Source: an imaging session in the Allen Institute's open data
# What visual cortex does between the pictures

In this experiment the screen is blank for two thirds of the task. A picture appears for a quarter of a second, then gives way to half a second of grey. The grey is always the same, but the cortex does not treat it that way. In the deepest planes imaged here, nearly one neuron in five became active after particular pictures had gone, and typically stayed active until the next flash. Near the surface, a small, coordinated group rose during the grey after almost any picture. Between the two lay a band rich in cells that marked the moment a picture vanished.

The mouse added an experiment of her own. After 36 minutes she stopped working for water. Her cortex went on signalling changes of picture, and her legs often went on responding to them.

## The circuit and the experiment

Primary visual cortex (V1) receives input from the thalamus mainly in layer 4 and deep layer 3, and passes it to the layers above and below. Inhibitory neurons near the surface adjust this flow according to the animal's state. Here the calcium indicator jGCaMP8s was targeted to the cell bodies of excitatory and inhibitory neurons alike, so a cell's type can only be guessed from what it does.

The session followed 3,681 neurons in a column 400 µm wide, in eight planes at recorded depths of 38 to 270 µm, each sampled about 11 times a second. Activity is given as the percentage change in fluorescence (ΔF/F). The depths are approximate, and the lower four planes may lie 30 to 50 µm deeper than recorded. Timings are good to about 30 ms.

The mouse, a six-month-old female, was at the training stage in which natural images replace gratings. One of eight images flashed repeatedly, and she earned water by licking when it changed. The hour of task had five minutes of blank screen on either side and was followed by a short film. While working, she caught 95 of 121 changes (79%) and licked at 16% of repeats. In the last 24 minutes she caught 3 of 125, although she still licked at all ten drops given free. She ran almost throughout, typically near 40 cm/s.

## Different depths report different moments of a flash

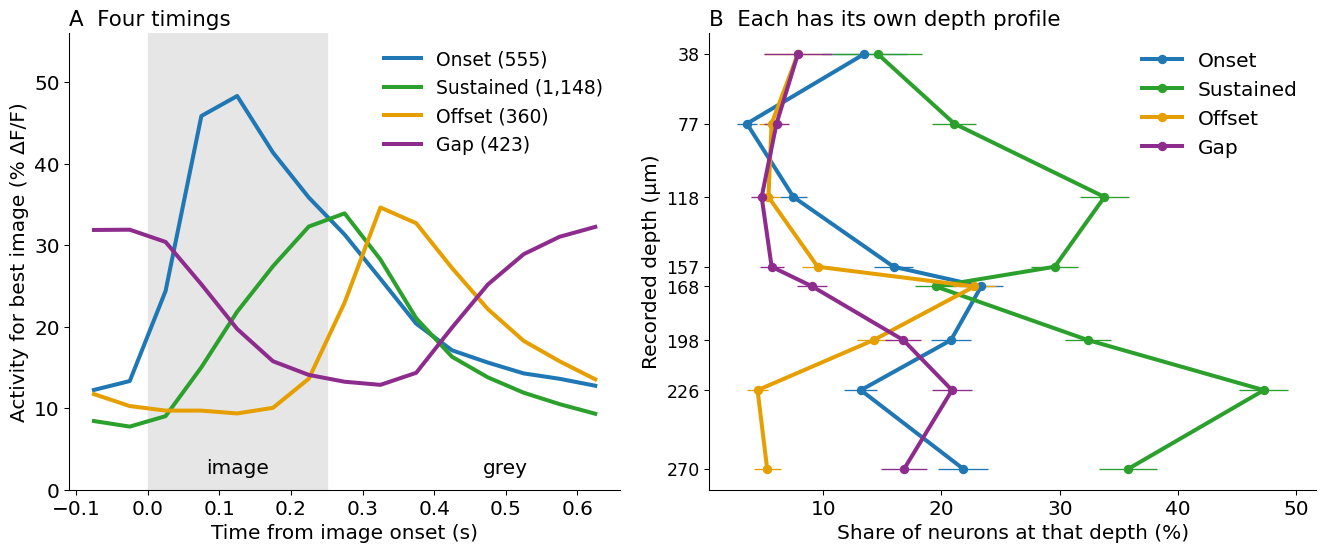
Two thirds of the neurons (68%) followed the flashes of at least one image with a repeatable swing of more than 10% ΔF/F. With flash times scrambled, fewer than 1% did. The share rose from 36% at 77 µm to 86% at 226 µm, in line with the depth gradient reported for gratings (O'Herron et al., 2020, eNeuro). Many of the others were simply not interested in these pictures: 42% of them responded reliably to the film.

The responsive cells divided up the flash cycle. Onset cells, 15% of all neurons, peaked about 100 ms after the image appeared. Sustained cells (31%) climbed until it ended. Offset cells (10%) peaked about 100 ms after its disappearance, and gap cells (11%) peaked later in the grey. These names cut a continuum and describe each cell's response to its best image. In separate sets of trials 88% of cells kept the same label, but only 58% of those driven by a second image kept it for that image, so timing depends on the picture as well as the cell.

The mixture changed sharply with depth. Offset cells made up 23% of the neurons at 168 µm, against 5% at both 118 and 226 µm. Onset cells were spread more widely, at 21–23% of neurons at 168, 198 and 270 µm. Gap cells became common just below the offset band, at 17–21% of neurons in the three deepest planes, against about 6% in the upper four. The pattern held in both parts of the task, and also when twice the usual background fluorescence was subtracted.

One guess is that the offset band marks a zone of fast thalamic input, since a patch of image that darkens at onset brightens at offset. Its offset cells were not specialists in both transitions, however: 55% also gave an onset response to some image, as did 56% of the other responsive cells there. Layers were not identified directly. Cell bodies were crowded at 198 and 226 µm, and larger and sparser at 270 µm, so many gap cells may lie in layer 4 itself.

## Deep cells hold something like a negative afterimage

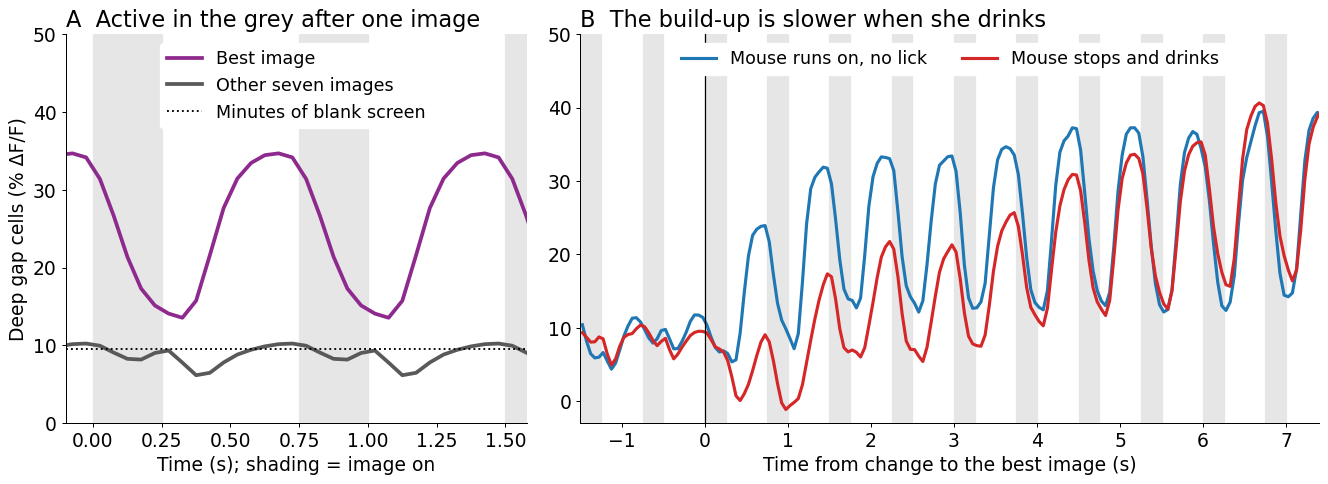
The 286 gap cells in the three deepest planes were selective about a picture that was no longer there. They began to rise 100 to 150 ms after their best image disappeared, and averaged 33% ΔF/F late in the gap. After the other seven images they averaged 10%, the same as during minutes of blank screen. They were therefore doing more than returning to rest. Nor was this the fading glow of a response to the image, because their fluorescence fell during the flash and rose afterwards.

Every image had its own set of gap cells, from 10 to 57 of them. From deep gap cells alone, the preceding image could be identified in 93% of held-out gaps, where guessing gives about one in eight. Other deep cells identified it just as well, perhaps through calcium lingering from the flash.

The image that excited a cell afterwards tended to suppress it while on screen. On its first flash after a change, the best image held these cells at about 6% ΔF/F, against 11% at changes between other images. The difference had this sign in three quarters of the cells.

Suppression followed by overshoot is what a negative afterimage would produce. If the retina or thalamus adapts to the light and dark patches of a picture, plain grey briefly resembles that picture in reverse. A rebound from inhibition within the cortex could do the same, and this session cannot separate the two. Delayed, orientation-selective responses lasting about two seconds are known to follow flashed gratings in mouse V1 (Funayama et al., 2015, PLoS Biology). What this recording adds is how common such activity is with natural images, and how strongly it is concentrated at depth.

## The trace outlasts a change, but falters while the mouse drinks

A new image did not immediately erase the old one. In the gap after the first new flash, the old image's gap cells retained 32% of their selective signal, and one cycle later they retained 13%. Onset cells were down to 13% after a single cycle. Across the population, the previous image could be identified on 91% of change flashes and 60% of second flashes, with chance at 14%. Much of this is probably lingering calcium: when only the fresh rise at the second flash was counted, accuracy was 25%.

After a rewarded change, the new image's gap cells built up slowly. They reached only 8% ΔF/F in the first gap and needed about seven flashes, or five seconds, to reach 33%. This looks like a memory strengthening with repetition, but the unrewarded trials show a much faster rise. When the mouse ran through a change without licking, the same cells reached 24% in the first gap and 32% in the second. When she braked without licking, they reached 15% in the first. Measured from the resting level, one flash therefore sets up about half of the trace and two set up most of it, while the long delay goes with stopping and drinking. A drop in cortical gain could explain this, as could eye or eyelid movements, which were not measured.

Such a trace could in principle supply the comparison that the task demands, but nothing here shows that the mouse used it. It was no stronger before hits than before misses (p = 0.43, with only 26 misses). At matched running speeds it was as large after she quit as before, about 38% against 37%. It behaves like an automatic sensory after-effect.

## A small surface group rises whenever the pictures pause

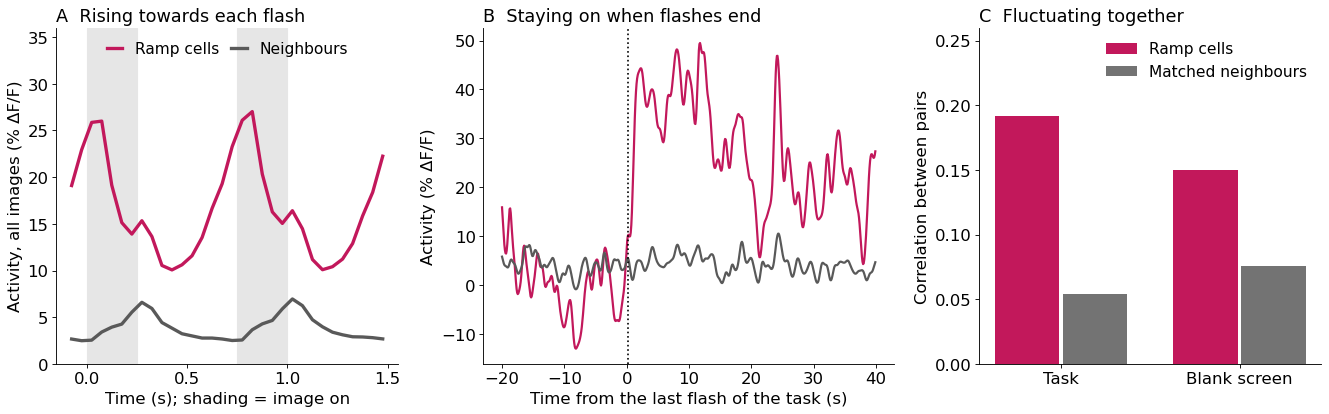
The upper three planes held a different kind of activity in the grey. Here 63 of 1,089 neurons (6%) ramped upward late in the gap after most images, typically seven of the eight. These ramp cells climbed from 10% to 26% ΔF/F, peaked just after the next image arrived, and then fell. The climb was as large when the mouse stood still as when she ran. Their overall level did depend on the picture, ranging from 6% to 31%, and this was not explained by how strongly each picture drove the other neurons.

A ramp before a predictable event suggests anticipation. Yet when the flashes ended for good, these cells rose further, averaging 35% over the next 20 seconds against 10% in the preceding two minutes. That was a single event, during which the mouse also sped up, but three quarters of them were more active over the long blank periods than during the task. The simpler reading is that most images suppress them and grey releases them.

They also fluctuated together. With the average response to each image removed, the flash-to-flash correlation between two ramp cells was 0.19. For neighbours matched in depth and signal strength it was 0.05. The correlation was still 0.18 for pairs more than 250 µm apart, and on the blank screen it was 0.15, twice that of the neighbours. Discounting running, licking and the fluctuation common to all cells left 0.14, against 0.01 for the neighbours. A late rise alone does not produce this coherence: 182 deep cells passed the same test for ramping, and their remaining correlation was only 0.01.

The best guess is that many of the surface ramp cells are VIP interneurons, which excite cortex indirectly by inhibiting other inhibitory cells. Genetically identified VIP cells ramp between familiar images in this task and are suppressed at image onset (Garrett et al., 2020, eLife). VIP cells also tend to be activated by locomotion (Dipoppa et al., 2018, Neuron), and 57% of the ramp cells increased with speed, twice the overall share. If the guess is right, the pattern is already present at this stage of training.

## Gap cells that share a picture also fluctuate together without it

The rest of the column was loosely coupled, with an average pairwise correlation of 0.04. Most of that came from one fluctuation shared by virtually every cell. It accounted for about 4% of a cell's flash-to-flash variance and was nearly unrelated to running speed (r = 0.07). It could reflect arousal or blood flow, and heavier background subtraction more than halved the average correlation.

Beneath it lay finer groups. Deep gap cells that preferred the same image had a correlation of 0.065, against 0.027 for those preferring different images. The grouping was present on the blank screen before the day's first flash. With the common fluctuation and running discounted, the two values were then 0.025 and 0.003, and the same-image value exceeded all of 1,000 shuffles of image preference. Onset cells and deep sustained cells showed the same tendency more weakly, at 0.007 and 0.012 for same-image pairs.

Gap cells sharing an image were no closer together than other pairs, at 211 against 215 µm on average, so light spilling between neighbours is an unlikely cause. These scattered groups probably share inputs or connect to one another. Whether training shaped them cannot be told from one day.

## Running strengthens the image code and alters its pattern

The mouse rarely rested, so the effects of running come from short pauses late in the task, when licking no longer accompanied them. Activity rose with speed in 28% of neurons and fell in 16%, where chance would give about 1% in total. Each cell's relation to speed was similar on the blank screen (r = 0.66 across cells). Increases dominated at 198 and 226 µm, where they occurred in about 44% of cells. At 168 µm, decreases outnumbered increases, 31% to 24%. These effects were somewhat patchy within planes, so small movements of the brain may account for part of them.

Differences between a cell's responses to the eight images are less vulnerable to such movement. Across all cells, running enlarged these differences about 1.3-fold during the flash and 1.4-fold during the gap. Among the four timing groups, gap cells gained most in the gap, about 1.65-fold. Running was more than a volume control, however. After allowing for noise, the patterns of image preference at rest and at speed correlated at only 0.7 to 0.8. Changes in inhibition could reweight the cells in this way, and so could a shift in gaze.

## The change signal survives when the mouse quits

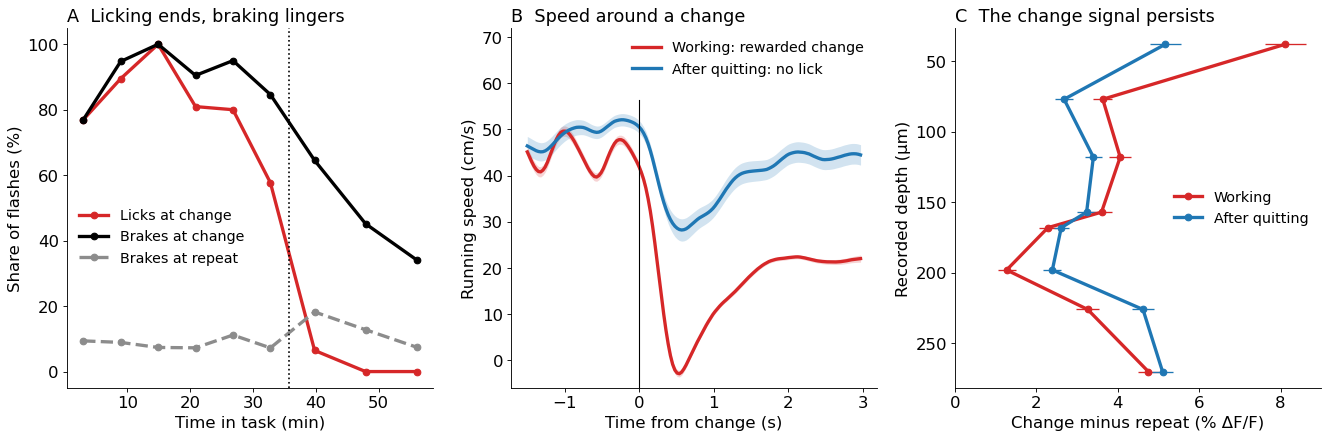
A changed image evoked 2.3 times the average response of the same image repeated. A fifth of all neurons responded significantly more to changes, and 1% responded less. This is the standard result, and it is commonly attributed to adaptation, in which recently used inputs weaken while a new image arrives through fresh ones (Hu et al., 2021, PLoS Computational Biology).

The extra response had a distinct depth profile. It was 6.7% ΔF/F in the sparse top plane, probably layer 1, fell to 1.7% at 198 µm, and rose again to 4.9% at 270 µm. Heavier background subtraction halved its average size but preserved this shape. A minimum near the presumed input zone would fit adaptation that accumulates as signals pass through cortical synapses.

When the mouse quit, the extra response averaged over the column barely moved: 3.3% before and 3.4% after. A readout of the population built from the working period separated changes from repeats almost as well afterwards, scoring 0.98 and then about 0.95 on a scale where 0.5 is chance and 1 is perfect. Some things did shift. The top plane's change signal fell from 8.1% to 5.2%. That of the three deepest planes rose from 2.9% to 3.9%, but hardly differed in the first 200 ms, so the rise may only reflect her no longer stopping to drink. The average response to repeats nearly halved. Her running changed too: its speed had swung by about 11 cm/s with every flash, and now swung by only 2. Because she quit only once, the neural shifts cannot be separated from movement, satiety or elapsed time.

Her running showed that changes still reached behaviour. While working, she braked to less than half her speed on 98% of hits. After quitting, she still braked at 45 of 99 changes that she ran into and did not lick at, against 12% of repeats. Over the remaining 24 minutes, braking fell from 61% to 33% of changes, and from 17% to 7% of repeats.

For a given image, a larger V1 response in the first 220 ms went with harder braking. The rank correlation was 0.35, or 0.24 after allowing for time and prior speed (p = 0.015). Spontaneous stops during repeats brought no such increase, so braking itself is unlikely to have produced it. But V1 was far from deciding the outcome. Braking depended strongly on the picture, and the image that drove V1 hardest stopped her only 2 times in 14, while another did so 8 times in 10. While she was working, the early response did not distinguish hits from misses (p = 0.49).

## What this column appears to do

In this one mouse, the upper 300 µm or so of V1 carried several messages in each three-quarter-second cycle. A middle band marked the end of each picture. Deeper cells became active according to which picture had just gone, and a small surface group climbed through nearly every gap, from a level that depended on the picture. Change was signalled most strongly at the top and bottom of the column, whether or not the mouse acted on it. Many of her late misses were therefore not failures to see: the cortex registered the change and she often slowed for it, but she no longer licked.

